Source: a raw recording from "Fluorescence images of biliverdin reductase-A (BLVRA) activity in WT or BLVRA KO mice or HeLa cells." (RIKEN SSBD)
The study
Wild-type and Blvra-/- mouse embryonic fibroblasts (SV40 large T-immortalised) expressing NIR-GECO1-P2A-EGFP were imaged before and after 1 µM ionomycin, a Ca2+ ionophore, in two independent experiments. NIR-GECO1 needs biliverdin as chromophore; biliverdin reductase-A converts biliverdin to bilirubin.

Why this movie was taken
It is one Blvra-/- recording in the set ("N1" in the file name is probably the first experiment); wild-type controls also received ionomycin. Left, grey: NIR-GECO1 (635 nm excitation), an inverse indicator that dims when Ca2+ rises; weak signal may include autofluorescence. Right, green: the same field, free EGFP (488 nm), an expression reference, not a calcium sensor. Confocal, one plane, 20x, 1.242 µm/pixel, about 611 x 621 µm per panel. 30 unevenly spaced frames, 0 to 826 s. Addition time is not recorded; it is inferred to fall between frames 3 and 4 (43-64 s), where the raw field jumped 28 µm. The jump was removed by translation and cropping. Focus probably shifted there too, which would affect both panels. Lightly smoothed; fixed contrast per channel, gamma 0.7, so brightness cannot be compared between panels or movies; no bleach correction.

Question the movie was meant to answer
Does NIR-GECO1 signal in Blvra-/- fibroblasts change around and after ionomycin addition, relative to EGFP, and if so when and in which cells?

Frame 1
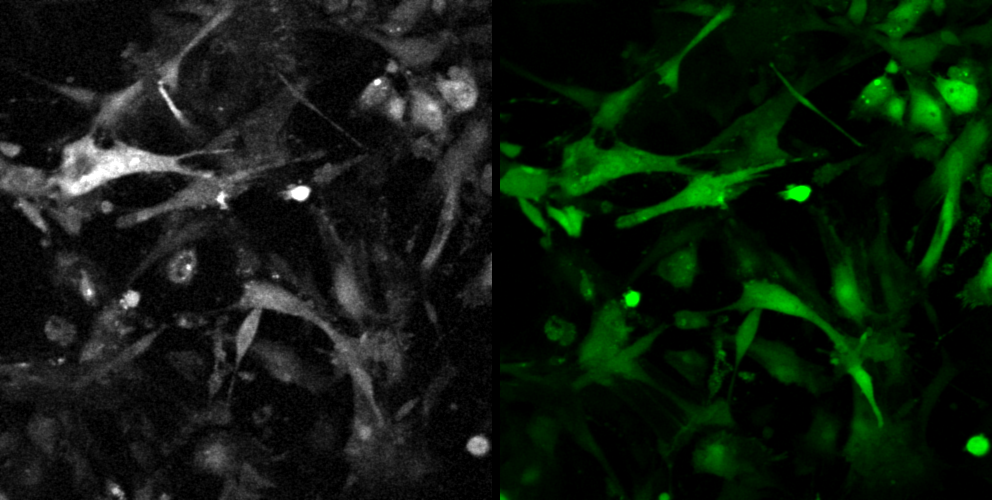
These are mouse fibroblasts lacking biliverdin reductase-A, each translating one transcript into two separate proteins: NIR-GECO1 and free EGFP. NIR-GECO1 fluoresces only after binding biliverdin, which heme oxygenase makes from heme. Without BLVRA, less biliverdin should be converted to bilirubin, so more sensor can probably become fluorescent. Fibroblasts normally keep cytosolic Ca2+ near 100 nM by pumping it out of the cell and into the ER. Ionomycin will carry Ca2+ across those membranes, and the inverse sensor should dim while EGFP reports expression.

No ionomycin is thought to be present yet, so this is the resting baseline. Spread and spindle-shaped fibroblasts have measurable NIR-GECO1 signal, leaving room for a fall. The large branched cell has by far the strongest NIR-GECO1 signal among the spread cells but only moderate EGFP, whereas several spindle cells show the reverse. Chromophore loading, resting Ca2+ or protein turnover could differ between cells; one frame cannot separate these. A darker oval in the branched cell is probably its nucleus, with less sensor than the cytoplasm. Compact, rounded bodies bright in both channels may be dying cells, and a thin rod bright only in the NIR-GECO1 channel is probably autofluorescent, so neither is a dependable Ca2+ readout.

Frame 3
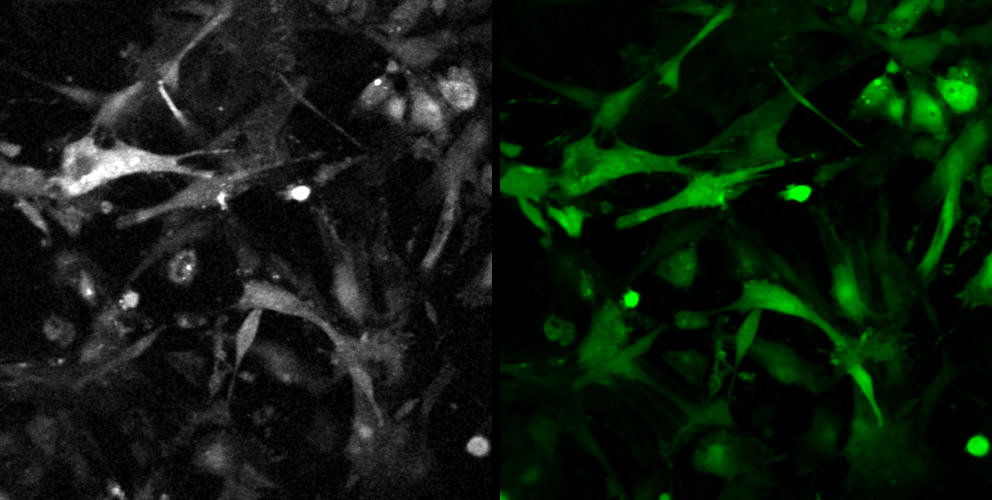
The fibroblasts are still at their resting baseline. NIR-GECO1 shows no sustained, cell-wide fall or rise in the branched cell, the spindle cells or the clustered cells, and EGFP is equally steady. By frame count this is the third image, nominally about 43 s because of the uneven spacing, so it is probably the last one before the inferred ionomycin addition.

Ca2+ pumps are probably balancing leak into the cytosol, and no large spontaneous Ca2+ rise is evident, although brief ones could fall between images. The NIR-GECO1 differences between cells persist, so they more likely reflect stable differences in chromophore loading, sensor amount or resting Ca2+ than cells caught mid-transient. The lack of obvious dimming also argues against strong bleaching so far, making this a useful reference for a later fall. It says nothing yet about the ionomycin response.

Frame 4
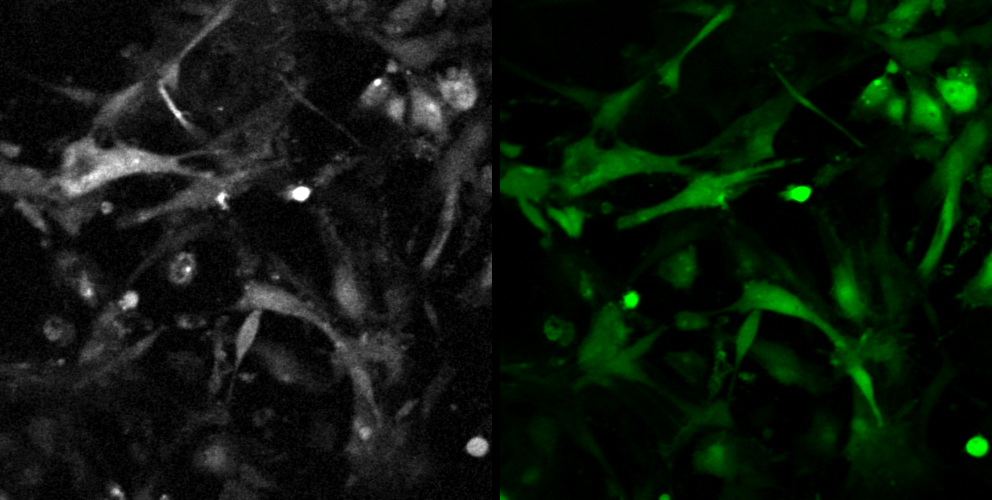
Cytosolic Ca2+ shows no clear change yet; these cells have probably shifted relative to the optical plane instead. NIR-GECO1 and EGFP fall together, by about a third in the branched fibroblast and about a quarter in the crossing cell, so sensor relative to expression stays at its resting level. EGFP does not report Ca2+, so a Ca2+ rise would have dimmed NIR-GECO1 alone.

The size of the loss follows cell shape. Many thin, spread cells lose both signals strongly, the small spindle cell beside the long curved fibroblast loses little, and one tall rounded body brightens slightly in both. That fits a plane now lying a little higher in the culture, and the changed outlines of the crossing cell in EGFP fit it too.

This is the fourth image, recorded at about 64 s and the first after the inferred addition. Ionomycin may therefore already be entering membranes, and Ca2+ binding would lower the sensor's fluorescence within seconds without any loss of protein. A small early rise could hide under the shift, but the matched fall gives no evidence for one. A further NIR-GECO1 fall with EGFP steady would favour Ca2+.

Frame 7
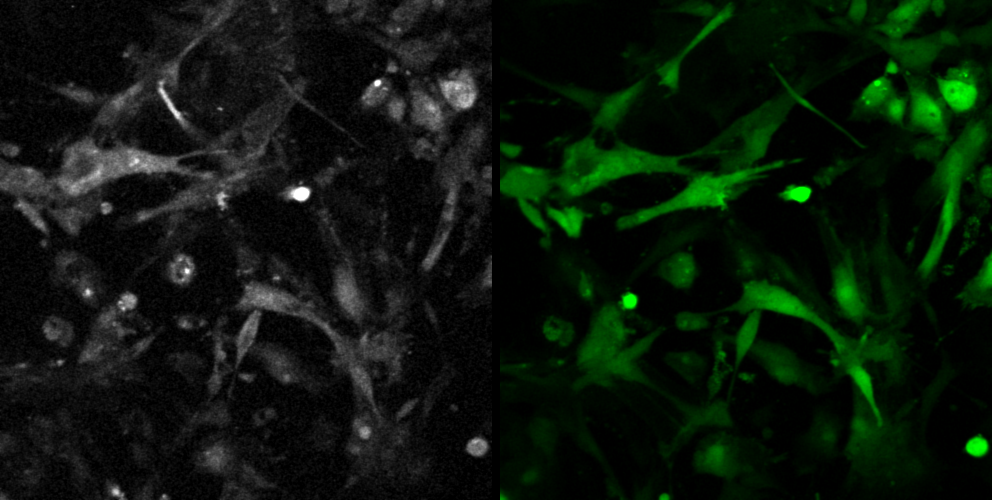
Cytosolic Ca2+ probably rises steeply in many of these fibroblasts late in this interval. Both proteins first brighten together in the fifth image as focus partly returns. In the sixth, NIR-GECO1 slips slightly against EGFP in several cells, and in the seventh it drops sharply. Relative to EGFP, it halves in the branched and crossing cells and falls by about 20-35% in the long curved cell and its small spindle neighbour. The clustered cells differ: one loses half its relative signal, another less than a tenth. EGFP does not fall, so neither a focus shift nor protein loss explains this step, and bleaching should be more gradual.

The seventh image was recorded at about 129 s, earlier than its label, so the step comes roughly 45-85 s after the inferred addition. The delay may reflect ionomycin mixing and entering membranes, or a later addition than inferred.

Bright specks persist in the branched cell as its diffuse signal falls, perhaps lysosomal or autofluorescent material. The rod holds its brightness, which argues against a loss of far-red excitation. Two rounded bodies also lose about half of their relative signal, so they probably hold responsive sensor rather than being dead debris.

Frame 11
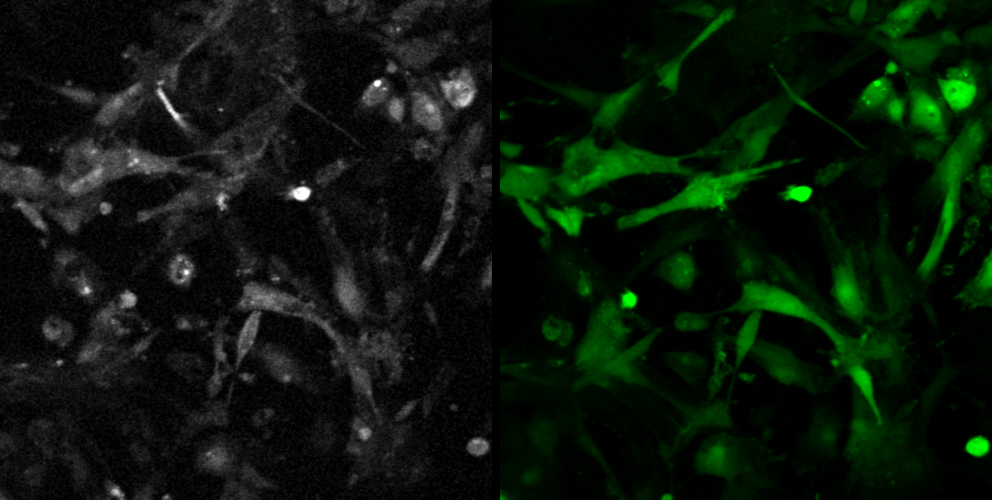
Cytosolic Ca2+ probably rises somewhat further in the branched and crossing fibroblasts at first, then stays high. Their NIR-GECO1 falls from about half to about two-fifths of its resting level relative to EGFP by 199 s, then nearly levels off, while EGFP and outlines hold steady. Ionomycin influx and Ca2+ pumping may be approaching a new balance, or the sensor may be nearing saturation; dimming alone cannot tell these apart.

The long curved fibroblast dims only a little more and its small spindle neighbour stays level. One clustered cell even regains a part of its loss, rising from about half to about two-thirds of resting at steady EGFP. Its pumps may have recovered some ground, though a slight change in its shape or height is possible. Because these cells share the same illumination, uniform bleaching is unlikely to explain such different courses.

Within the branched cell, an elongated patch beside the nucleus and several specks stand out as the surrounding cytoplasm dims. They may be autofluorescent organelles or trapped sensor, and thicker cytoplasm could also account for the patch. The remaining signal therefore need not all be Ca2+-free sensor.

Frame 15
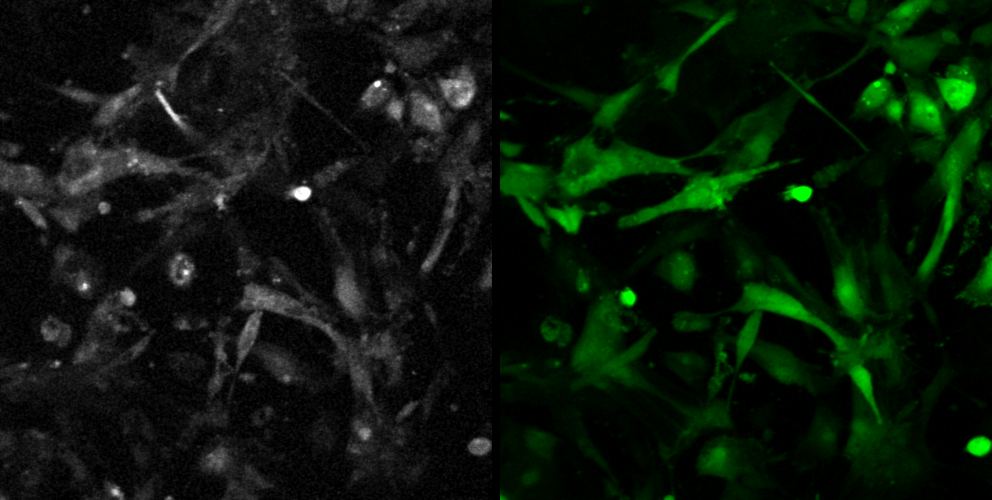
Cytosolic Ca2+ probably remains raised, and the cells' mechanics now change visibly. NIR-GECO1 stays low and nearly level in the branched fibroblast, the long curved cell and its small spindle neighbour, with no visible recovery, so ionomycin influx may still match or exceed pumping. With the sensor possibly near saturation, a level signal does not prove constant Ca2+.

The faint fibroblast behind the crossing cell draws in its margin, and its outer extension collapses from a broad sheet into a narrow strand. A thin spindle process that crosses this extension is bowed toward the faint cell's body by about 5-7 µm until 342 s, then is straight one image later, at 370 s. The abrupt change suggests that the shrinking extension had been holding the process aside and lost its grip. Nearby outlines hold, so a whole-field focus shift fits poorly.

Sustained Ca2+ can drive myosin II contraction through calmodulin and myosin light-chain kinase, and that is my guess here; ordinary migration or local detachment could look the same. Where such cells move or thin, further NIR-GECO1 dimming need not mean more Ca2+.

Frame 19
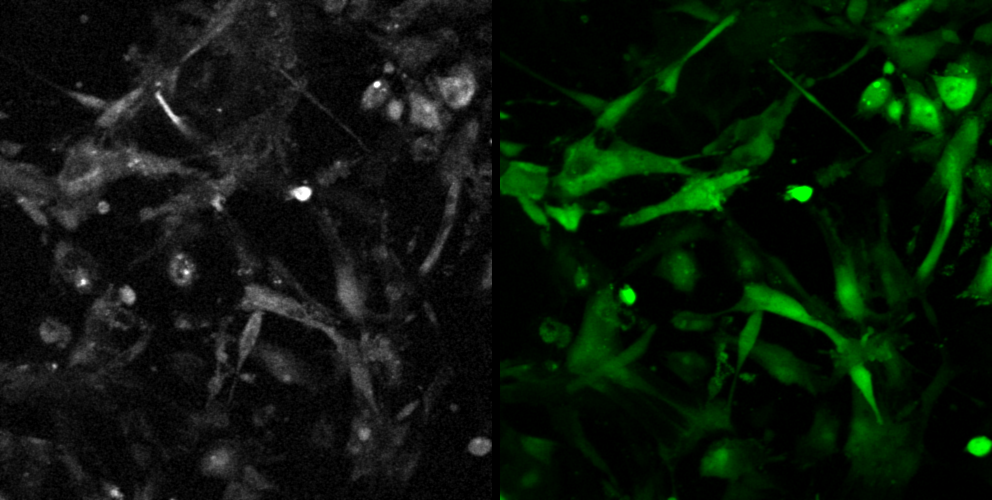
The crossing fibroblast loses a long attachment and recoils, while another cell undergoes a delayed Ca2+ rise. The crossing cell's thin process shortens by roughly 40 µm between 399 and 427 s, then by less in each image, and ends as a blunt arm. A small EGFP-positive speck stays near the former tip, probably a membrane fragment still stuck to the substrate. This fast, decaying retraction suggests a tensed process whose adhesion failed, too quick for steady crawling.

The spread neighbour at the branched cell's broad end loses about a third of its remaining NIR-GECO1 between 456 and 513 s without a matching fall in EGFP. Its border pulls in and thickens over the same images. Cytosolic Ca2+ therefore probably rises again in this cell, well after the shared step, perhaps as its membrane or stores yield.

The fibroblast behind the crossing cell keeps drawing in: its margin becomes rounded and EGFP gathers near its body. These changes support my contraction idea, with Ca2+-driven myosin II pulling and perhaps calpain cutting adhesion proteins, but spontaneous tail release remains possible. NIR-GECO1 stays nearly level in the branched and long curved cells.

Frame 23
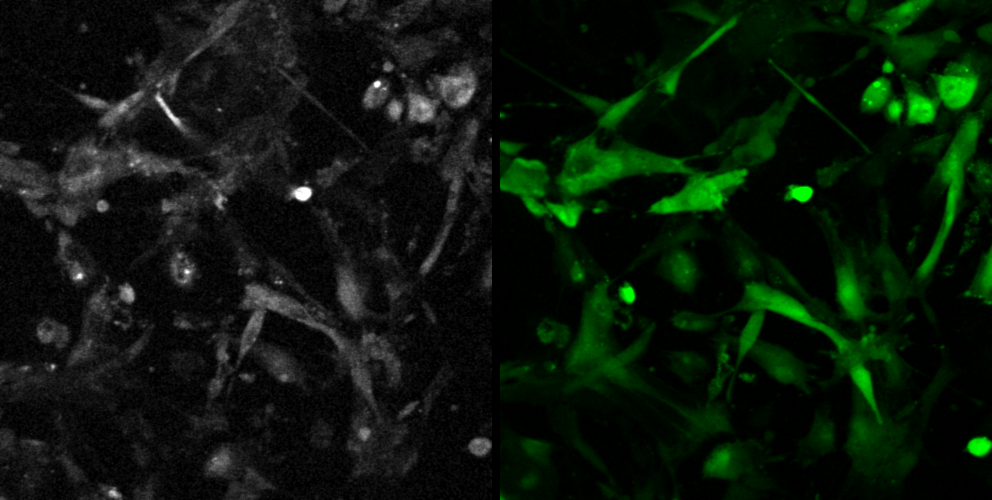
The crossing fibroblast now loses the arm on its opposite side, so contraction probably continues while cytosolic Ca2+ stays raised. That pointed arm shortens by about 35 µm, slowly at first, fastest between 570 and 598 s, while its EGFP-filled body stays bright and becomes compact. The earlier process recoiled at once and then slowed; this slow start fits adhesions that yield one after another under sustained myosin II pull. Ordinary tail retraction could look similar.

A small elongated cell beside the branched cell's spread neighbour loses about half its NIR-GECO1 by 541 s while its EGFP holds, then shortens. Like its neighbour just before, it probably undergoes a delayed Ca2+ rise followed by contraction. The neighbour's border meanwhile bulges into EGFP-rich lobes, perhaps where pressurised cytoplasm pushes out weakened cortex.

The fibroblast behind the crossing cell becomes dimmer in EGFP, and the strand linking it to its far neighbour beads and fades. Thinning, movement out of the optical plane or leakage through a damaged membrane could each explain the dimming. Two faint fibroblasts near the compact bright body also narrow. NIR-GECO1 stays low in the branched and long curved cells.

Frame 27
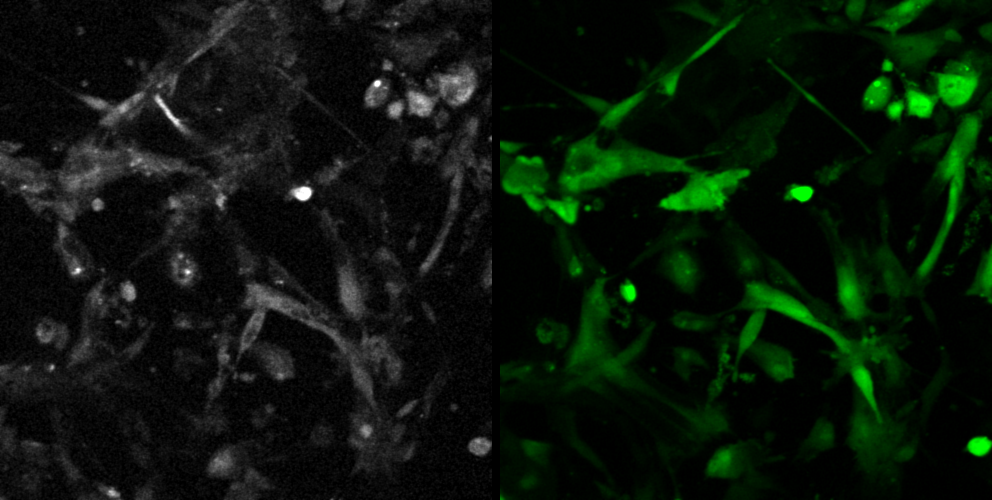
The faint fibroblast behind the crossing cell is probably losing its membrane barrier after prolonged Ca2+ overload. Its EGFP falls by more than half across the whole cell between 627 and 741 s and becomes granular, while its outline stays largely in place. Contraction should concentrate EGFP, so free EGFP escaping through a leaky membrane now fits better than at 627 s. The weak signal in its NIR-GECO1 channel hardly changes, which argues against the cell simply leaving focus, although that signal may be largely autofluorescence. In sister recordings of both genotypes, many cells also lose EGFP faster than NIR-GECO1 signal. Sustained Ca2+ can damage membranes through calpain, phospholipases and ATP loss, but no viability dye tests this.

The crossing cell keeps bright EGFP, so its membrane is probably intact. Its pointed end withdraws only about 15 µm more, slower than before, so its contraction may be nearly complete. Contraction reaches other cells: the small spindle cell's long tail detaches and withdraws by about 40 µm, and the fibroblast beside it draws in its broad end.

NIR-GECO1 shows no clear recovery in the branched and long curved cells, so Ca2+ probably remains high.

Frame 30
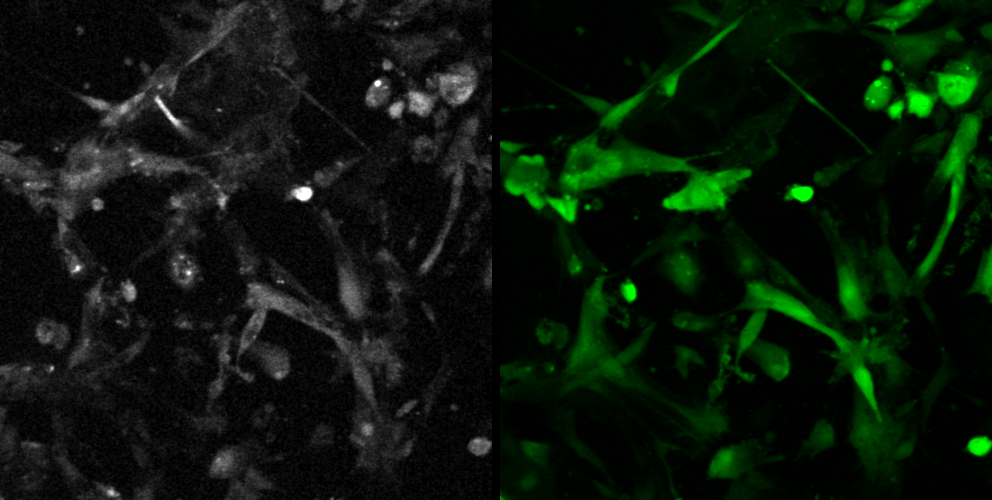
Many of these fibroblasts have settled into a Ca2+-loaded state, but damage still advances in a few. NIR-GECO1 stays low and nearly level in the branched cell, the long curved cell and its small spindle neighbour. Pumps have not visibly restored the baseline, although a saturated sensor or bleaching could hide a partial recovery.

The crossing fibroblast barely shortens further and keeps its EGFP, so its contraction has probably met the resistance of its remaining adhesions and compressed cytoplasm. The faint fibroblast behind it stays granular and loses more of its little remaining EGFP, consistent with most having already leaked out. The fibroblast beside the small spindle cell rounds its broad end further and gains a bright rim. The spread neighbour of the branched cell keeps its rounded, bleb-like lobes, so its cortex has probably not recovered. In lymphoma cells ionomycin disrupts the actin cytoskeleton (PMC3918691), which could weaken the cortex here too.

Overall, the clearest EGFP-independent NIR-GECO1 fall came by the image labelled 171 s, recorded at about 129 s, across many spread cells, and shape changes followed. That order supports an ionomycin-driven Ca2+ rise, but without the recorded addition time or a vehicle control it does not prove one.

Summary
These Blvra-/- fibroblasts make NIR-GECO1 and free EGFP from one transcript. NIR-GECO1 needs biliverdin to fluoresce and dims when Ca2+ binds, so NIR-GECO1 falling while EGFP holds suggests rising Ca2+. Times here are the labels; the images are unevenly spaced and some were recorded up to about 55 s earlier than labelled.

Resting cells stayed steady to 57 s. At 85 s, just after the inferred addition, both proteins dimmed equally, so this was a focus shift. By 171 s (recorded at 129 s), NIR-GECO1 had dropped in many spread cells while EGFP held, probably as ionomycin carried Ca2+ into the cytosol. The branched fibroblast dimmed further to 199 s, then stayed low to 826 s, so pumps did not visibly restore the baseline. Two cells beside it dimmed again later, at 456-541 s.

Shape changes followed. A faint fibroblast drew in by 399 s; the crossing cell recoiled from one attachment at 399-427 s and lost most of its opposite arm by 627 s; the small spindle cell's tail detached after that. Sustained Ca2+ probably drove myosin II contraction; in cancer-associated fibroblasts, retraction involves myosin light chain and Ca2+ signalling (PMC5390003). From 627 to 741 s the faint cell lost over half its EGFP, probably through a leaking membrane.

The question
Partly answered. Yes, NIR-GECO1 falls relative to EGFP and mostly stays low. The clearest step is in the seventh image, roughly 45-85 s after the inferred addition. Relative to EGFP, the branched and crossing cells lose about half at once and about 60% or more soon after; the long curved and small spindle cells lose about 20-35% at the step; the clustered cells range from under a tenth to half, and one then partly rebounds. The rod holds its brightness throughout, so the light source did not weaken. Gradual bleaching may add to the later drift, since NIR-GECO sensors bleach faster than some near-infrared proteins (PMC7723245), but cannot explain the step. Wild-type fibroblasts in two sister recordings also dim after ionomycin, so dimming does not depend on BLVRA loss; the delay varies between recordings. Without a recorded addition time, vehicle control or Ca2+ calibration, the cause and size of the Ca2+ rise are unproven.

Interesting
1. Two neighbouring cells show a second, delayed NIR-GECO1 fall without EGFP loss, together with or just before their own contraction. A late failure of Ca2+ handling in single cells could set when each contracts; adhesion strength is an alternative. The delayed falls are clear, their cause is a guess. Test with faster imaging, Ca2+-free medium, blebbistatin and calpain inhibitors.

2. The faint fibroblast loses EGFP and becomes granular while its outline and weak NIR-GECO1-channel signal stay, yet the crossing cell keeps bright EGFP. Ca2+ overload may make only some membranes leak. Confidence is moderate, since the residual signal may be autofluorescence. Test with a membrane-impermeant DNA dye, z-stacks and later imaging.

3. The resting NIR-GECO1 to EGFP balance differs greatly between cells, despite their shared transcript. Biliverdin supply, heme oxygenase activity, sensor turnover or resting Ca2+ could vary. The difference is clear, its cause unknown. Test by adding biliverdin, inhibiting heme oxygenase, and calibrating each cell with low and saturating Ca2+.

